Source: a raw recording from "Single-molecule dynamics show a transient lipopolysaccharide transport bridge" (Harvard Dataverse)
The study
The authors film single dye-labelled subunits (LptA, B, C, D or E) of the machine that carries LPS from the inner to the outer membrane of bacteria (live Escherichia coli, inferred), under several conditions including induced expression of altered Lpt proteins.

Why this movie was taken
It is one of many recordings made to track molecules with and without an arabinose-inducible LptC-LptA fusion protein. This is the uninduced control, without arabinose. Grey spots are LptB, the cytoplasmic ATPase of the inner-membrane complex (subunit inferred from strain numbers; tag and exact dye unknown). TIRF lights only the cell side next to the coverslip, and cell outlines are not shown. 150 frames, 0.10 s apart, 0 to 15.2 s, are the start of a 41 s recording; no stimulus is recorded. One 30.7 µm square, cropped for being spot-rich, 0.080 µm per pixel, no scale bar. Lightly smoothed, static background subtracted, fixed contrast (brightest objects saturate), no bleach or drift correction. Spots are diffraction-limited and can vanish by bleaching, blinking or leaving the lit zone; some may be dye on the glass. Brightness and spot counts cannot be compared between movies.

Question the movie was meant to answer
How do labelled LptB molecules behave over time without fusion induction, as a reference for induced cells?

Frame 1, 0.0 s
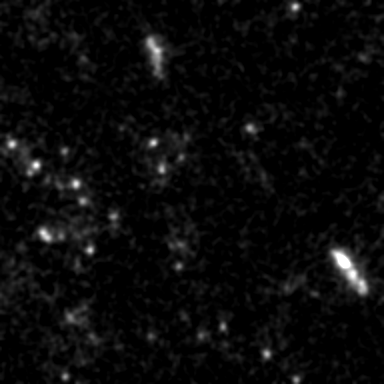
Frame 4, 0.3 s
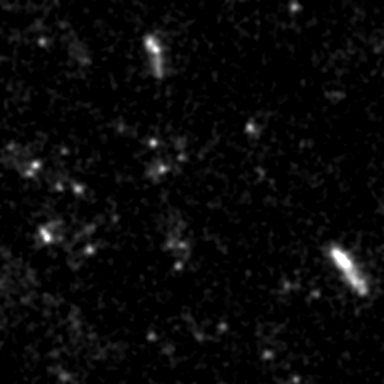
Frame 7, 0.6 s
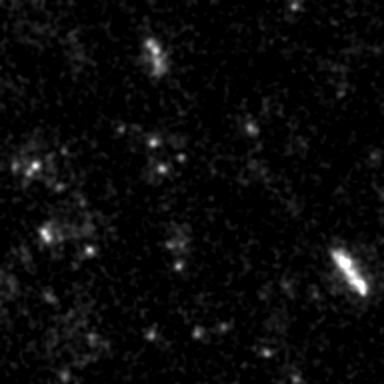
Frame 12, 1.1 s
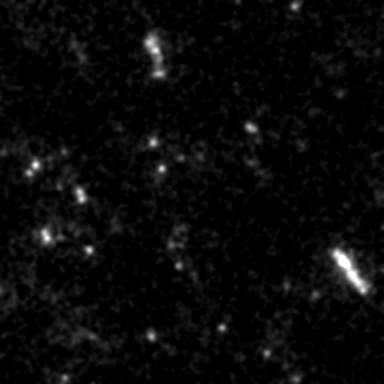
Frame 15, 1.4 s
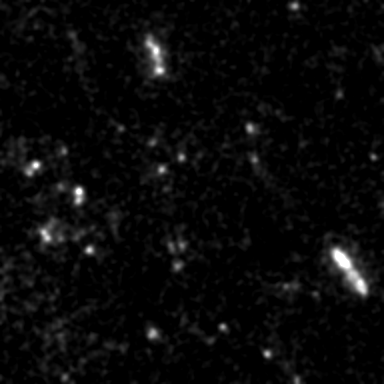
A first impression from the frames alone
One sub-micrometre place is occupied by LptB label again and again through the movie. Seen: the notes treat these appearances as separate events, but sheet positions at 0.0 (dim), 2.6, 9.9, 12.0-12.5, 13.4 and 14.3-15.2 s all fall within roughly 0.4 µm of one another. No clear spot shows there in many sampled frames between 2.8 and 9.9 s. Brightness differs between visits, and the label shifts by a few tenths of a micrometre within some of them, more than the jitter of the isolated neighbour. Inference: repeated capture of different mobile complexes at a preferred place (a pole, or a patch with free bridge or outer-membrane partner) would do this. So would one loosely confined dye with long dark states, or a small lit contact area of one cell. A rigidly glass-bound dye fits less well because of the shifts.

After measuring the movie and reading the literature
LptB label reappears near one place
In one bacterium, label on a part of the machine that exports outer-membrane lipid appeared at four clearly separate times in 15 seconds in the same sub-micrometre area, moving each time it was visible, but the strictest test could not tell this from ordinary reappearance inside a small lit cell.

What matters most first: the tests that would show a preferred place, a laser-power series, a second colour for the outer-membrane partner, an outline of this cell and the full 41 s, cannot be run here, and the fairest test that could be run did not support it.

LptB is the ATPase under the inner-membrane part of the LPS export machine. The first reader saw label return to one place in an uninduced cell, and this is true for one place in one movie. Bright label is there in six bouts, but the last three are parted by only three to five dark frames, so I keep four separate groups: frames 1-2, 25-28, 95-100 and 118-150. Frames 44-93 are dark. Single positions cover about 0.6 by 0.9 µm within a rod-like haze about 2.2 µm long.

Is this tighter than the lit rod predicts? Bout means say yes (p = 0.006 for four groups), but averaging a moving label shrinks the spread. First positions say no: p = 0.13 for four groups, 0.016 for six bouts. The place was chosen after the fact, out of 49 scanned. Simulated free diffusion at the measured speed seldom clusters as tightly (1 of 32 cells, or 0 of 55), while slower diffusion does so in 2 of 8 and 3 of 21. Clustering beyond chance is therefore undecided.

Within visits the label moves 0.037 µm² per 0.1 s, 17 times the static neighbour, so it is not held still. TonB, another protein of the same membrane, is confined to a radius of 0.27 µm (PMC5147803), and labels in E. coli are known to vanish and reappear (PMC11301680). A second, weak spot at the rod's other end at frames 120 and 122 hints at a second label, without showing that different visits are different molecules.

Places of this kind occur in all five other movies under a loose criterion, but 4 of 13 in the phase movies lie off any outline, and one movie loses all of its places when longer gaps are required. They are not enriched at cell ends: 6 of 13, where 40-59% of all on-cell detections lie near ends. Induced movies show fewer mobile places, but with two movies and threshold-dependent counts I claim nothing.

Processing could contribute. The movie is a projection of a curved cell, one spot-rich crop of the first 150 of 400 frames, with smoothing, background clipping and fixed contrast; dim label can look absent, and round-the-cell movement looks like a return. The source paper could not be read. I conclude: a real reappearance of moving label, most likely ordinary; repeated capture is neither shown nor excluded.

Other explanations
The ordinary 85% has two unseparated forms. 1) One label with long dark states in a loosely confined zone (about 45%). For: never two bright spots in a frame; cell signal falls to 22% between visits. Against: mean peak varies 65-95 between bouts; a weak second spot at frames 120 and 122 suggests another label in the rod or an overlapping cell. 2) Several labels seen in a small contact area or at one end of a tilted cell (about 40%). For: brightness varies; second spot dimmer at the other end. Against: the dim haze covers the whole rod, 9.8 at y 220 and 8.6 at y 232, so both ends are lit.
3) Repeated capture or retention of different complexes at a preferred place, such as an outer-membrane partner (about 8%). For: bout means tight. Against: label keeps moving, MSD 17 times the neighbour's; p = 0.13 on first localisations; recurrent places are not enriched at cell ends (4 of 9 in the uninduced phase movie, 6 of 13 over three, where 40-59% of all on-cell detections lie near ends); no partner labelled.
4) Dye on the glass (about 7%). Against: movement. For: 4 of 13 places chosen by the same criterion in phase movies lie more than 3 px off any outline, though the outlines may be slightly offset.

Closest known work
Nearest opened: PMC5147803 (passages): single TonB and FepA molecules in live E. coli are confined, TonB to a radius of 0.266 µm. Same: an inner-membrane-associated label moving in a zone far smaller than the cell. Differs: other protein and faster imaging; the passages read do not analyse returns after dark periods. PMC11301680 (passages): HaloTag dyes in E. coli; TMR switches repeatedly, and mobile molecules in thin cells are lost transiently and reappear. Same: ordinary reason for reappearance. Differs: cytoplasmic MutS; the dye here is unknown. PMC11898776 (passages): LPS is inserted along the cylinder and at division sites, not old poles, although LptD is all round the cell. Same machine and organism; differs: bulk LPS, and nothing on LptB visits. PMC13742822 (opened, no match). PMC9320997 (search result only): methods for temporal confinement. Left as new: only one more example, in LptB, of intermittent moving label.

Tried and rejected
First box was about 28 px too low, from the sheet's caption strip; discarded. The per-cell null had no usable cell in the main movie (6 segmented cells, none with >=4 mobile bouts); in phase movies 5 of 6 usable cells had p <0.05 and one had p = 0.98, but several had RMS near 0.07 µm and were probably blinking, nearly static spots. An eye count of 6 of 9 places at cell ends was replaced by a measured 4 of 9, with no enrichment over other detections. The claim of clustering beyond chance was lowered after the first-localisation test (p = 0.13). The idea that fusion induction turns mobile places into static ones was dropped: threshold-dependent counts, 4 against 2 movies. Tests that cannot be run here: laser-power dependence of off-times, partner colour, cell outline for this movie, and the full 400 frames.

